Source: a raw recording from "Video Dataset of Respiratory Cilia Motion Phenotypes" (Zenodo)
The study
The authors filmed mouse tracheal epithelium under different temperatures, drugs and ACE2 manipulation, to build a reference collection for computer-vision methods that analyse ciliary beating. The collection has 872 videos with ciliary-area masks and beat-frequency values; the masks and values are not available here.

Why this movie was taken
It is one of 14 control fields, a baseline for the treated samples, not chosen for a particular event. It shows a live tracheal explant from a BALB/c mouse (6-10 weeks) in L-15 medium with 10% FBS, within 2 days of collection, at 22 C, with the ciliated edge seen from the side. Single panel, label-free DIC (40x with extra 2.5x), one focal plane, so grey is optical contrast, not a marker. Field 64 µm wide, 0.0998 µm per pixel. 125 frames, 8 ms apart, 0 to 0.992 s, timed from the stated 250 frames/s. Pairs of raw frames were averaged, which blurs very fast motion; column stripes were subtracted and there was no registration. The clip is 1 s of a 6 s recording. No stimulus is recorded. Small motionless dark specks are probably dust. The larynx direction is unknown.

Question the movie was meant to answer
What motion, if any, is visible along the tissue edge, where, and with what rhythm and pattern?

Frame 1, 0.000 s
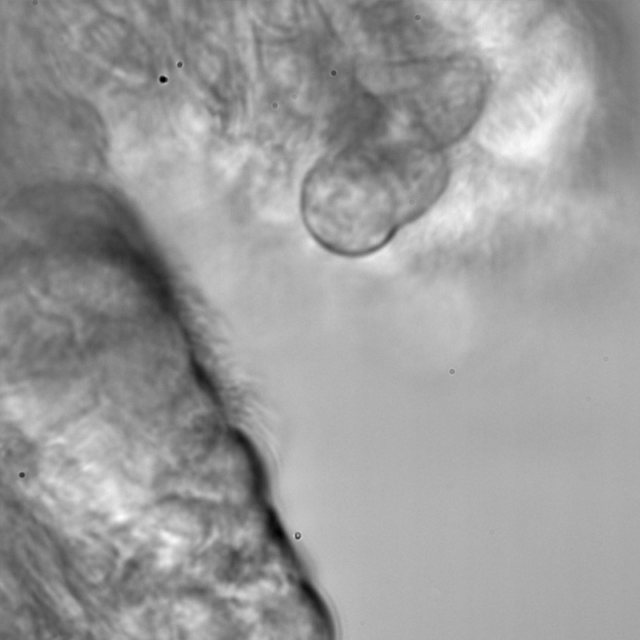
This is the living lining of a mouse trachea, seen edge-on, where multiciliated cells sit among secretory cells. Each multiciliated cell carries a dense tuft of motile cilia. In each axoneme, dynein arms use ATP to slide neighbouring microtubule doublets, and structural links turn that sliding into bending. A fast, extended effective stroke and a slower, bent recovery stroke together push fluid and mucus, toward the larynx in the intact airway. As an untreated baseline at 22 C, the explant tests whether its cilia beat, how fast, and how well neighbours coordinate. Cooling slows the beat; from other work I would expect several to roughly 15 beats per second here, so 8 ms sampling should resolve the cycle.

The epithelium retains a ciliated stretch about 20 µm long, where fine shafts project roughly 4-6 µm into the medium. The lowest cilia in this stretch arc over the neighbouring bulging surface, while shafts farther up stand out more steeply, so they may be at different stroke phases, though one still cannot establish beating. Beyond them the surface looks smooth, probably from secretory cells, lost cilia or cilia outside the focal plane. Opposite, rounded bodies up to about 10 µm across protrude from another tissue piece, probably swollen or detaching cells.

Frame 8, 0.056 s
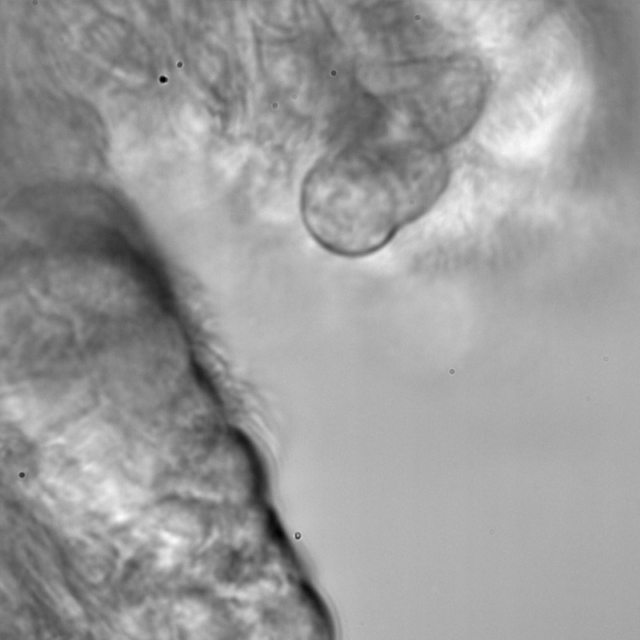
The multiciliated cells are alive and beating. Their shafts change lean and curvature from one 8 ms sample to the next, while the apical surface beneath them stays put, so the cilia are bending themselves and the tissue is not drifting. This fits dynein-driven sliding turned into bending. In the middle of the tuft, cilia that stood fairly steep at the start now lie lower and curve along the epithelium toward the bulging neighbour, with new gaps between them. The lowest cilia keep arcing over that bulge and change less, so the tuft does not move as one block, and neighbours are probably at different phases. No clear full cycle can be followed in 56 ms, so the rhythm and the effective-stroke direction remain open.

On the opposite tissue, the blurred fringe beside the rounded cells has become finely streaked. It is probably a second ciliated patch outside the focal plane, which my first note missed. The rounded cells themselves do not move.

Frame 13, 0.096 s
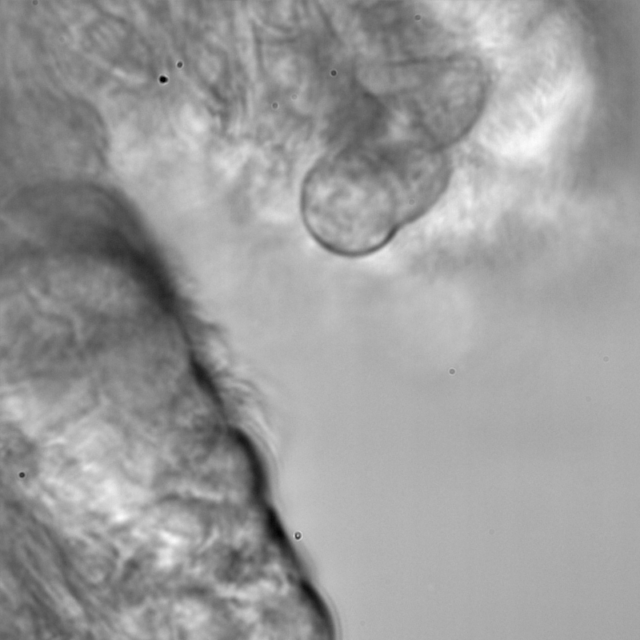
The multiciliated cells are now sweeping many of their cilia toward the bulge. Roughly 8-14 µm short of it, shafts that were short and separate around 0.040 s reach out between about 0.064 and 0.096 s, and their tips travel toward the bulging neighbour while the bases stay fixed. By 0.096 s some have arched outward in tapered clusters. Beside the bulge, other cilia lift instead: a few long shafts rise from the surface at 0.072-0.096 s with curved outer ends. Neighbouring parts of the tuft are therefore at different stroke phases, but one partial pass cannot establish a travelling wave or its direction.

The tips of the main group were moving the other way, away from the bulge, near 0.016 s. About half a cycle has then taken some 60 ms, so they probably beat at around 8 Hz, which needs repeats to confirm. This single sweep does not settle which stroke is effective.

The streaks in the opposite fringe have smeared again, supporting a second, out-of-focus beating patch.

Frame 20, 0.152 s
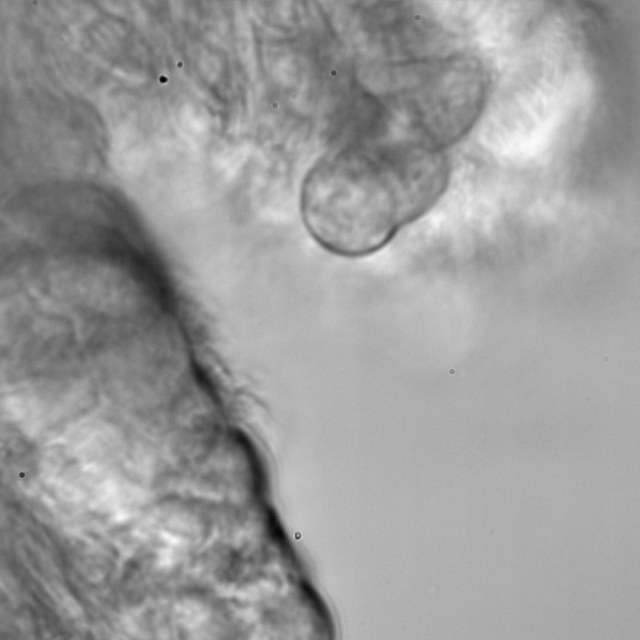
The multiciliated cells are drawing the main group of cilia back from the bulge. Shafts arched outward at 0.104-0.112 s bend and retreat away from it through about 0.160 s, lower over the surface than they went out, so by 0.136-0.152 s they look short and crowded. The sweep toward the bulge took about 30 ms and this return takes nearer 60 ms. Fast and high in one direction, slow and low in the other, is how tracheal cilia separate effective from recovery strokes (PMC6197291), so the stroke toward the bulge is probably the effective one, though a single focal plane could distort this.

The return peaks near 0.128 s, about 112 ms after the previous one, so the main group repeats at roughly 9 Hz. One repeat does not fix the rhythm.

Beside the bulge, cilia do something else at this moment. A long hooked shaft slides over the bulge from about 0.08 to 0.16 s, more slowly than its neighbours sweep. The return also shows first in the main-group cilia nearest the bulge, which suggests a phase lag without proving a wave.

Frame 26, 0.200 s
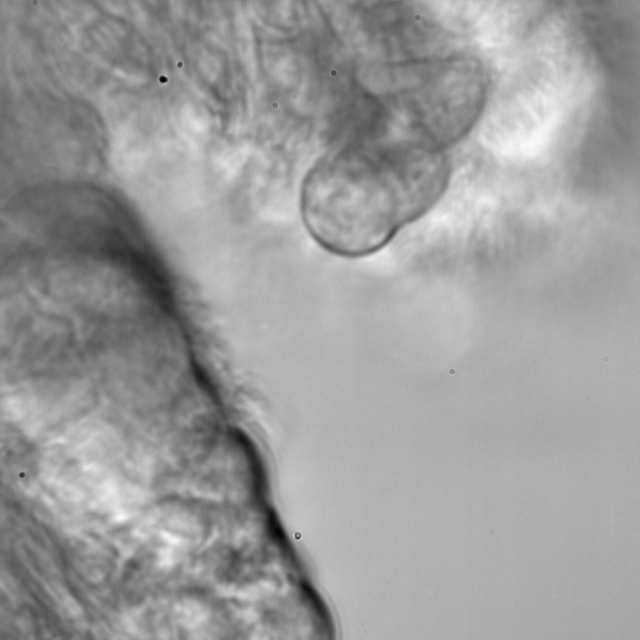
The multiciliated cells send the main group toward the bulge again, so the beat is now repeating. Cilia that were short and crowded near 0.160 s lean low toward the bulge at about 0.176-0.184 s, and their tips sweep that way through about 0.200 s. Matching sweeps centred near 0.080 and 0.200 s put the period at about 120 ms, or roughly 8 Hz. The same shafts pass low twice in each beat, once going out and once coming back, so counting every low position would double the rate.

Beside the bulge, the hooked shafts that had slid over it now draw back slowly and are not in step with this sweep. The different timing suggests that cilia only micrometres apart need not share one rhythm, perhaps because they belong to different cells.

If the stroke toward the bulge is effective, a lag spreading away from the bulge would be antiplectic. That is the classical description for airway cilia, but direct measurements in six species found waves mostly running with transport (PMC8827335), so it cannot be assumed here.

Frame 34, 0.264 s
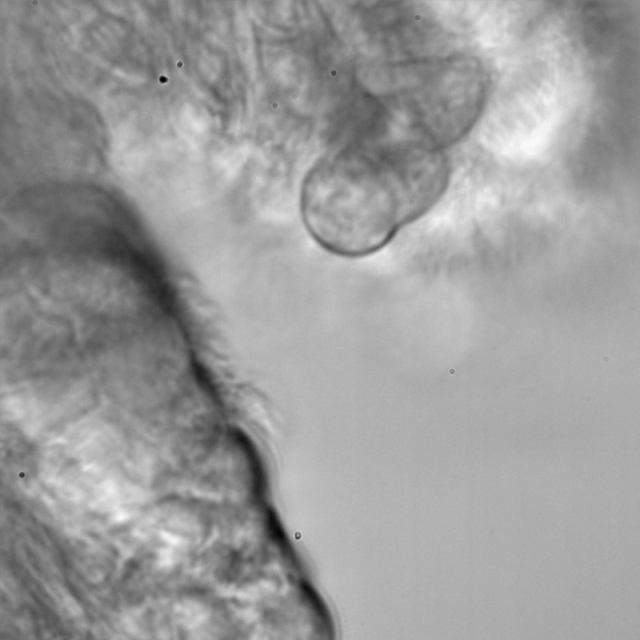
The multiciliated cells return the main group from the bulge, completing a second beat at the same pace. Cilia reach farthest out around 0.224-0.232 s as long arched shafts, then retreat low over the surface through about 0.264 s. The arched posture near 0.232 s repeats the one at 0.112 s, and the return peaks near 0.240 s instead of 0.128 s, so the period is about 110-120 ms, or 8-9 Hz. That lies within the range I expected for 22 C.

The cilia nearest the bulge within this group turn back first, and those a few micrometres farther out follow one or two samples later. Part of that delay is simply the tips travelling along the edge, so it is only suggestive of a phase lag.

Cilia beside the bulge now lift their tips clear of it, so they do beat, more slowly and on their own schedule. The unchanging lines hugging its contour are probably partly optical edge fringes. The opposite fringe is again finely streaked, as a second, out-of-focus patch would be.

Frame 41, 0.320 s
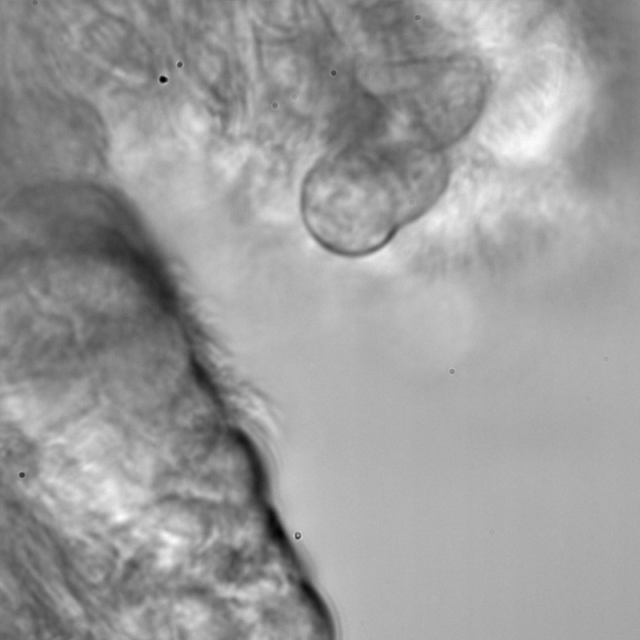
The multiciliated cells complete the recovery and launch a third sweep of the main group toward the bulge. Its cilia are short and drawn back around 0.272-0.288 s, begin to lean toward the bulge at about 0.304 s, and are moving fastest that way at 0.320 s. Sweeps near 0.080, 0.200 and 0.320 s now give a mean period of 120 ms, about 8 Hz. Mouse tracheal cilia in similar medium at 22-24 C averaged 12.6 Hz (PMC4199259), so this patch beats somewhat slowly, though regularly.

Between about 0.25 and 0.32 s, the cilia beside the bulge make their own, slower sweep over it. Long curved shafts are still crossing the bulge when the main group starts its much quicker stroke. The two sets keep separate timing although they share the same fluid, so coupling through that fluid is probably too weak to lock them.

The apical surface and the rounded cells opposite remain still.

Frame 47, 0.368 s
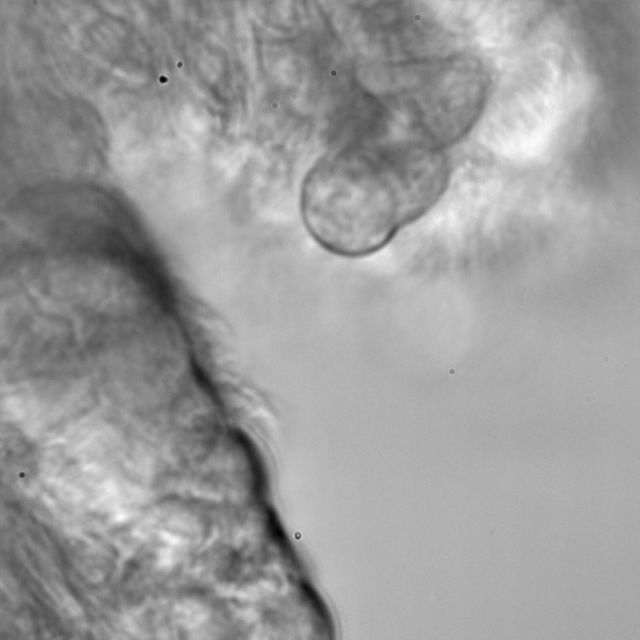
The multiciliated cells finish the third sweep and begin bringing the main group back. Tips reach toward the bulge until about 0.336-0.344 s. The shafts then arch outward through 0.352-0.368 s, and the return is at its fastest near 0.368 s. The same arched posture was present near 0.112 and 0.232 s, so the period remains 120-128 ms, about 8 Hz. The quick outward reach and slower, lower retreat again fit an effective stroke toward the bulge followed by recovery, although foreshortening in one focal plane could exaggerate the difference.

Beside the bulge, the slow sweep that began near 0.25 s ends at about 0.37 s. It took around 0.12 s, roughly the time the main group needs for a whole beat. Those cilia may be longer, more heavily loaded against the bulge, or simply slower, and the images do not choose between these.

The apical surface and rounded cells opposite remain still.

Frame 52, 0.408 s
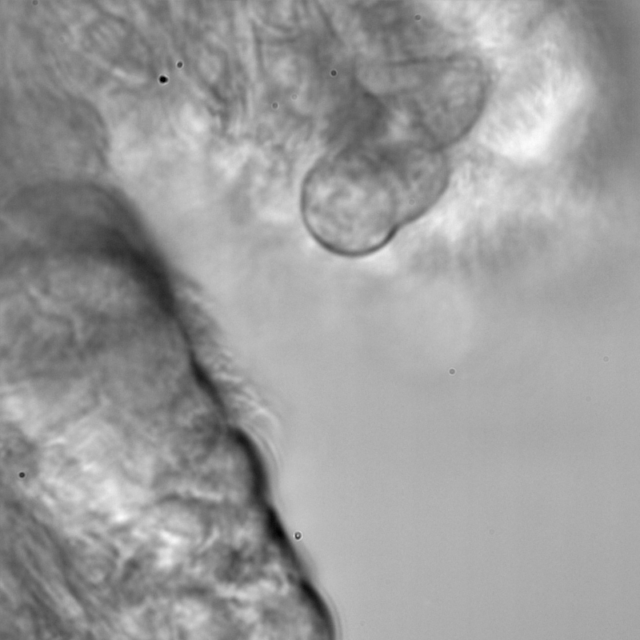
The multiciliated cells spend this interval in recovery, so it covers about a third of a beat and contains no new sweep. Main-group cilia lose their outward arch at about 0.376-0.384 s and retreat low over the surface. By 0.400-0.408 s they stand as short, dense clusters leaning toward the bulge with slightly hooked tips, ready for the next stroke. At a period near 124 ms, that sweep should come around 0.44 s.

The retreat stays closer to the epithelium than the outward reach did, so the bent cilia probably drag less fluid backward. That difference, repeated in each of the beats so far, is what lets a reciprocating cilium push fluid one way.

Beside the bulge, long shafts that had crossed it start drawing back, and move only slightly over these five samples. The apical surface beneath stays still.

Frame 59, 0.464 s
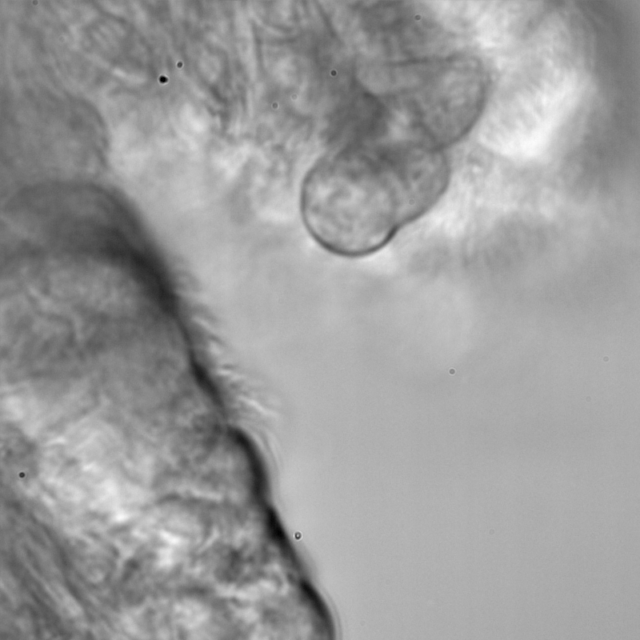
The multiciliated cells launch the predicted fourth sweep, so the main group stays regular to nearly half a second. Its short clusters separate at 0.416-0.424 s, extend low toward the bulge from about 0.432 s and sweep fastest near 0.448 s. By 0.464 s the shafts stand apart again before turning back. The sweep comes about 128 ms after the one at 0.320 s, and three intervals since 0.080 s average about 123 ms, or 8 Hz.

Beside the bulge, long shafts continue a gradual return away from it that began near 0.38 s, with no sign of joining this beat. The tuft therefore contains at least two rhythms within about 10 µm: a quick, repeatable one, and a slower one that has not yet repeated regularly. Adjacent multiciliated cells probably differ in beat rate, which limits how well they can work as one pump.

The steady timing of the main group gives no sign that its beat is running down.

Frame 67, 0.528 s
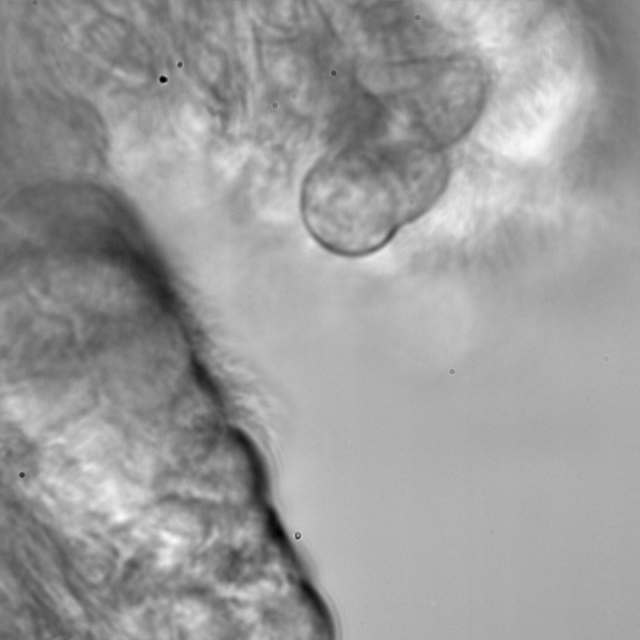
The multiciliated cells bring the main group through another recovery, and its next stroke starts less cleanly. Cilia arch outward and retreat from the bulge through about 0.472-0.504 s, fastest near 0.488 s, some 120 ms after the previous return. From 0.512 s some tips already move toward the bulge again, earlier than a 123 ms period predicts, while their neighbours remain short and crowded through 0.528 s.

The shafts blend together more than in earlier beats, so successive beats are not exact copies. The cilia may be slightly out of phase with one another, bundled differently or tilting out of focus. The pace still argues against a general slowdown.

Beside the bulge, several shafts extend their tips farther over it from about 0.46 s, while others keep drawing back. They do not act as one group. Fine streaks recur beside the rounded cells opposite, again consistent with another beating patch.

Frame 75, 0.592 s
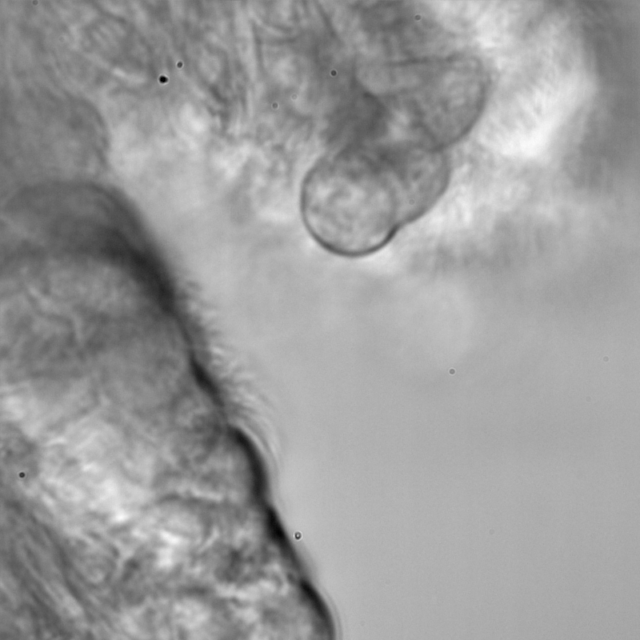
The multiciliated cells complete a fifth sweep of the main group and begin to recover it. Cilia lie long and low toward the bulge at about 0.544-0.560 s, then lift and shorten into separate shafts by 0.576-0.592 s. The posture at the start of the stroke recurs near 0.568 s, 120 ms after 0.448 s. Recurrences since 0.064 s now average about 126 ms, or 8 Hz, with any single timing uncertain by a sampling step.

This sweep is less sharply defined than the first four. Some tips had started early, by about 0.51-0.53 s, so the cilia in the group are no longer quite together.

The shafts now separate clearly, so the blending at 0.528 s was temporary. It probably reflected a passing difference in phase, bundling or tilt, rather than lasting clumping or loss of focus. The apical surface beneath stays still.

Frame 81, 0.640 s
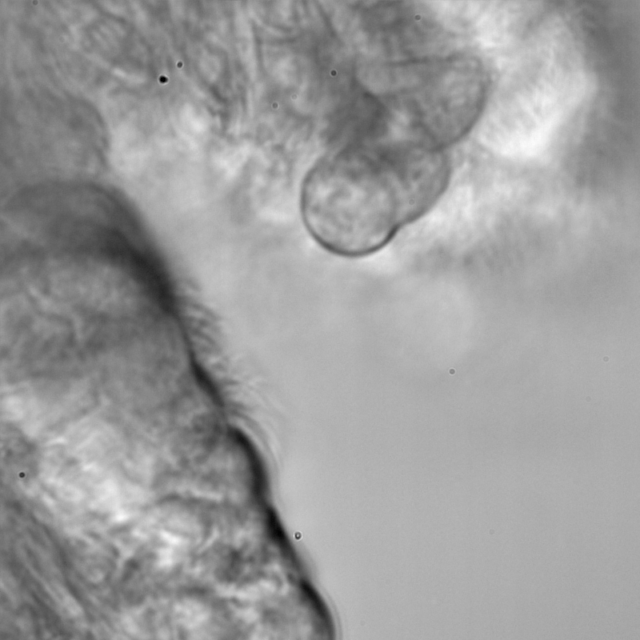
The multiciliated cells carry the main group through the rest of this beat and into recovery, without a clear change of pace. Cilia arch outward at about 0.608-0.616 s, then draw into dense clusters hooked toward the bulge by 0.632-0.640 s. The arched posture was last seen near 0.488 s, 128 ms earlier, and has recurred at about 0.112, 0.232, 0.360, 0.488 and 0.616 s. That fixes the mean period at 126 ms, about 8 Hz, independently of the sweeps themselves.

The hooked clusters resemble those at 0.264 s, 376 ms earlier, which is three such periods. Cilia within this group have therefore stayed together for five beats, probably because neighbours on the same cell share both mechanics and the fluid around them.

Beside the bulge, shafts still sweep and return singly, with no common rhythm. The apical surface beneath stays still.

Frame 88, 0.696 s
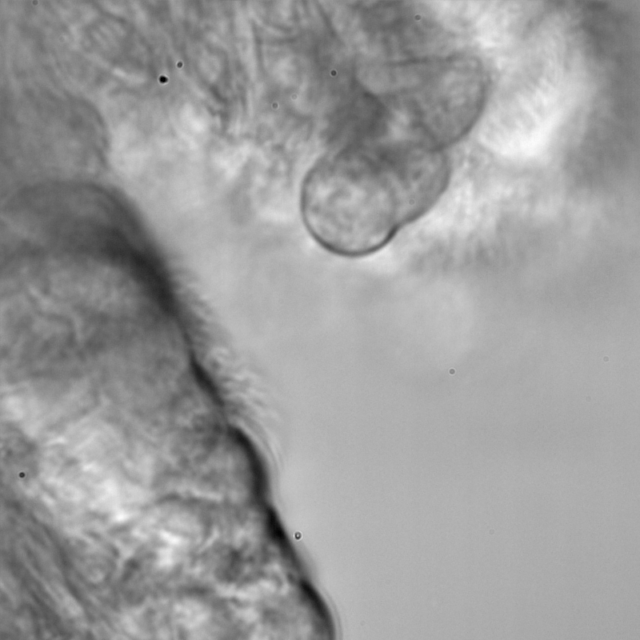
The multiciliated cells keep beating, but the main group no longer moves as cleanly together. From the dense clusters at 0.640-0.648 s, many shafts extend low toward the bulge through 0.656-0.688 s, and a sixth sweep can be placed near 0.664 s, weaker than the earlier ones. Others in the group already hold the outward-arched posture at 0.656 s and again at 0.696 s, only 40 ms apart, which a single shared 124 ms beat would not allow. Lower parts of the shafts are moving back from the bulge by 0.696 s.

Neighbouring cilia are probably out of step for this beat, or tilting through the focal plane. The start-of-stroke posture near 0.680 s still falls about 112 ms after the one at 0.568 s, so the pace is close to 8-9 Hz. Looser synchrony without obvious slowing points to imperfect coupling between cilia rather than failing dynein.

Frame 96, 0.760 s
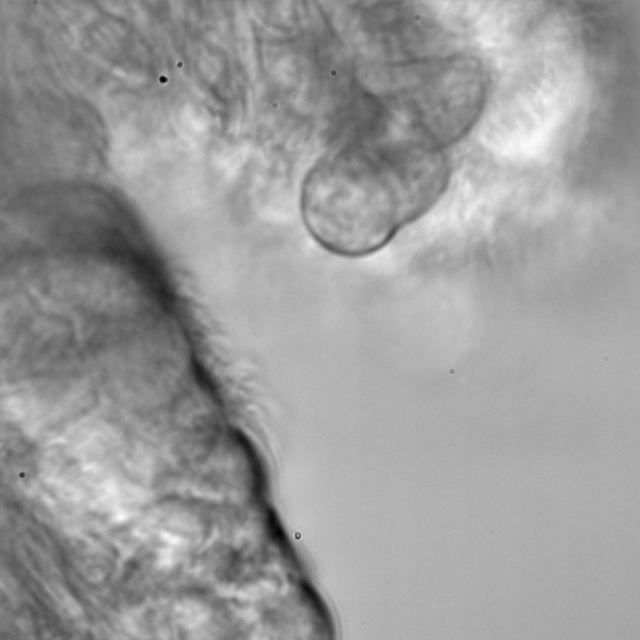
The multiciliated cells draw most of the main group back from the bulge and recover slowly from the looser beat. Shafts retreat through about 0.704-0.720 s and then stand short and separate, with curved tips, at 0.728-0.760 s. The outward-arched posture expected near 0.74 s does not appear, so this beat cannot be timed as cleanly as the first five. Neighbours remain partly out of step, and a lag between them cannot be resolved.

Each cilium's dynein-driven rhythm probably persists while weak fluid coupling lets phases drift, so the group loses its common posture before any cilium stops.

A second, out-of-focus patch beyond the rounded cells can now be timed roughly. Its broad sweep reversed near 0.30 s and again near 0.75 s, about 0.46 s apart, or close to 2 Hz. Cilia on that tissue therefore seem to beat about four times more slowly than the main group, although two reversals do not fix a rhythm.

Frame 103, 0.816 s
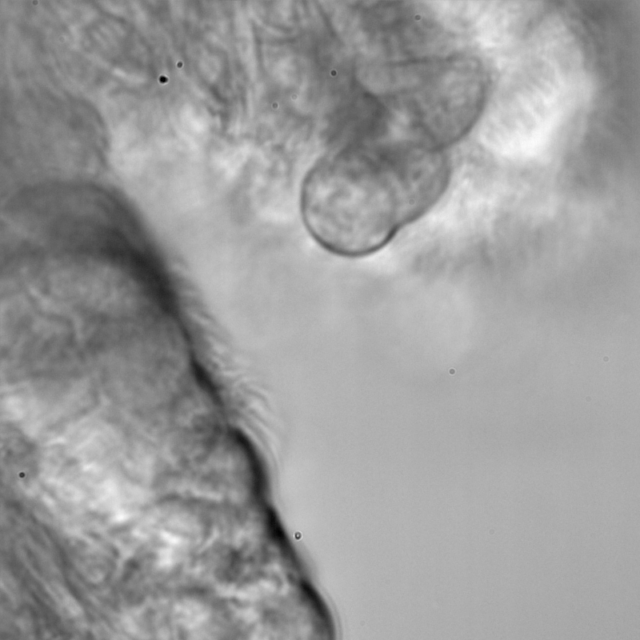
The multiciliated cells sweep the main group toward the bulge again, and the stroke is clearer than the last one. Cilia stand short and separate at 0.760-0.768 s, move toward the bulge fastest near 0.784 s, and lie long and low by 0.800-0.808 s. By 0.816 s some hold the outward-arched posture. The sweep follows the weak one near 0.664 s by 120 ms, so about 8 Hz has held through the looser interval.

The start-of-stroke posture near 0.800 s and the arch at 0.816 s are only 16 ms apart, compared with about 48 ms in the first five beats. Some cilia are therefore further through their stroke than others, and the earlier synchrony has been only partly regained. Coupling through the fluid may be pulling neighbours together again, but this beat does not prove it.

The apical surface beneath stays still.

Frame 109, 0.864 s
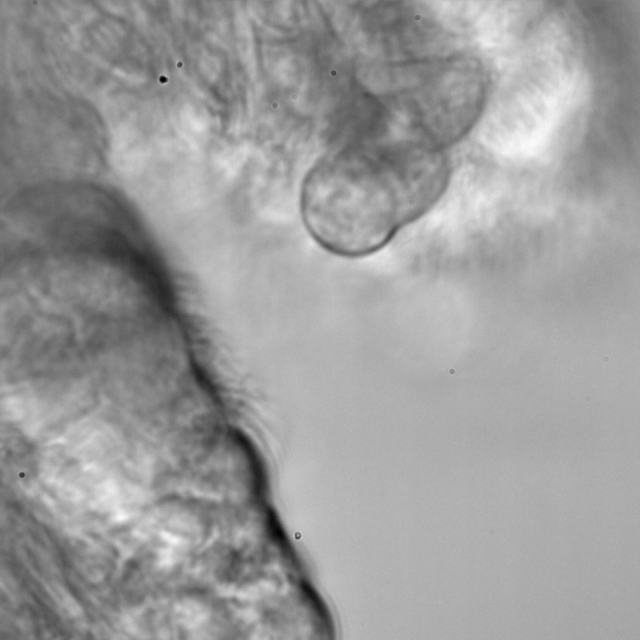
The multiciliated cells spend most of this interval returning the main group, with the cilia still not fully together. Lower parts of the shafts move away from the bulge through about 0.824-0.864 s, and short, dense clusters stand out by 0.840-0.864 s. Near 0.848 s, however, tips nearest the bulge briefly move toward it while those a few micrometres farther out move away. Neighbours in the same group are therefore at opposite phases for a moment, so a fixed lag is too strong a claim.

With the last sweep near 0.784 s and a period near 124 ms, the next should come at about 0.91 s.

Beside the bulge, cilia sweep over it and draw back as separate shafts, each taking about 0.1 s to cross. Synchrony within the tuft remains imperfect, as weak fluid coupling would allow.

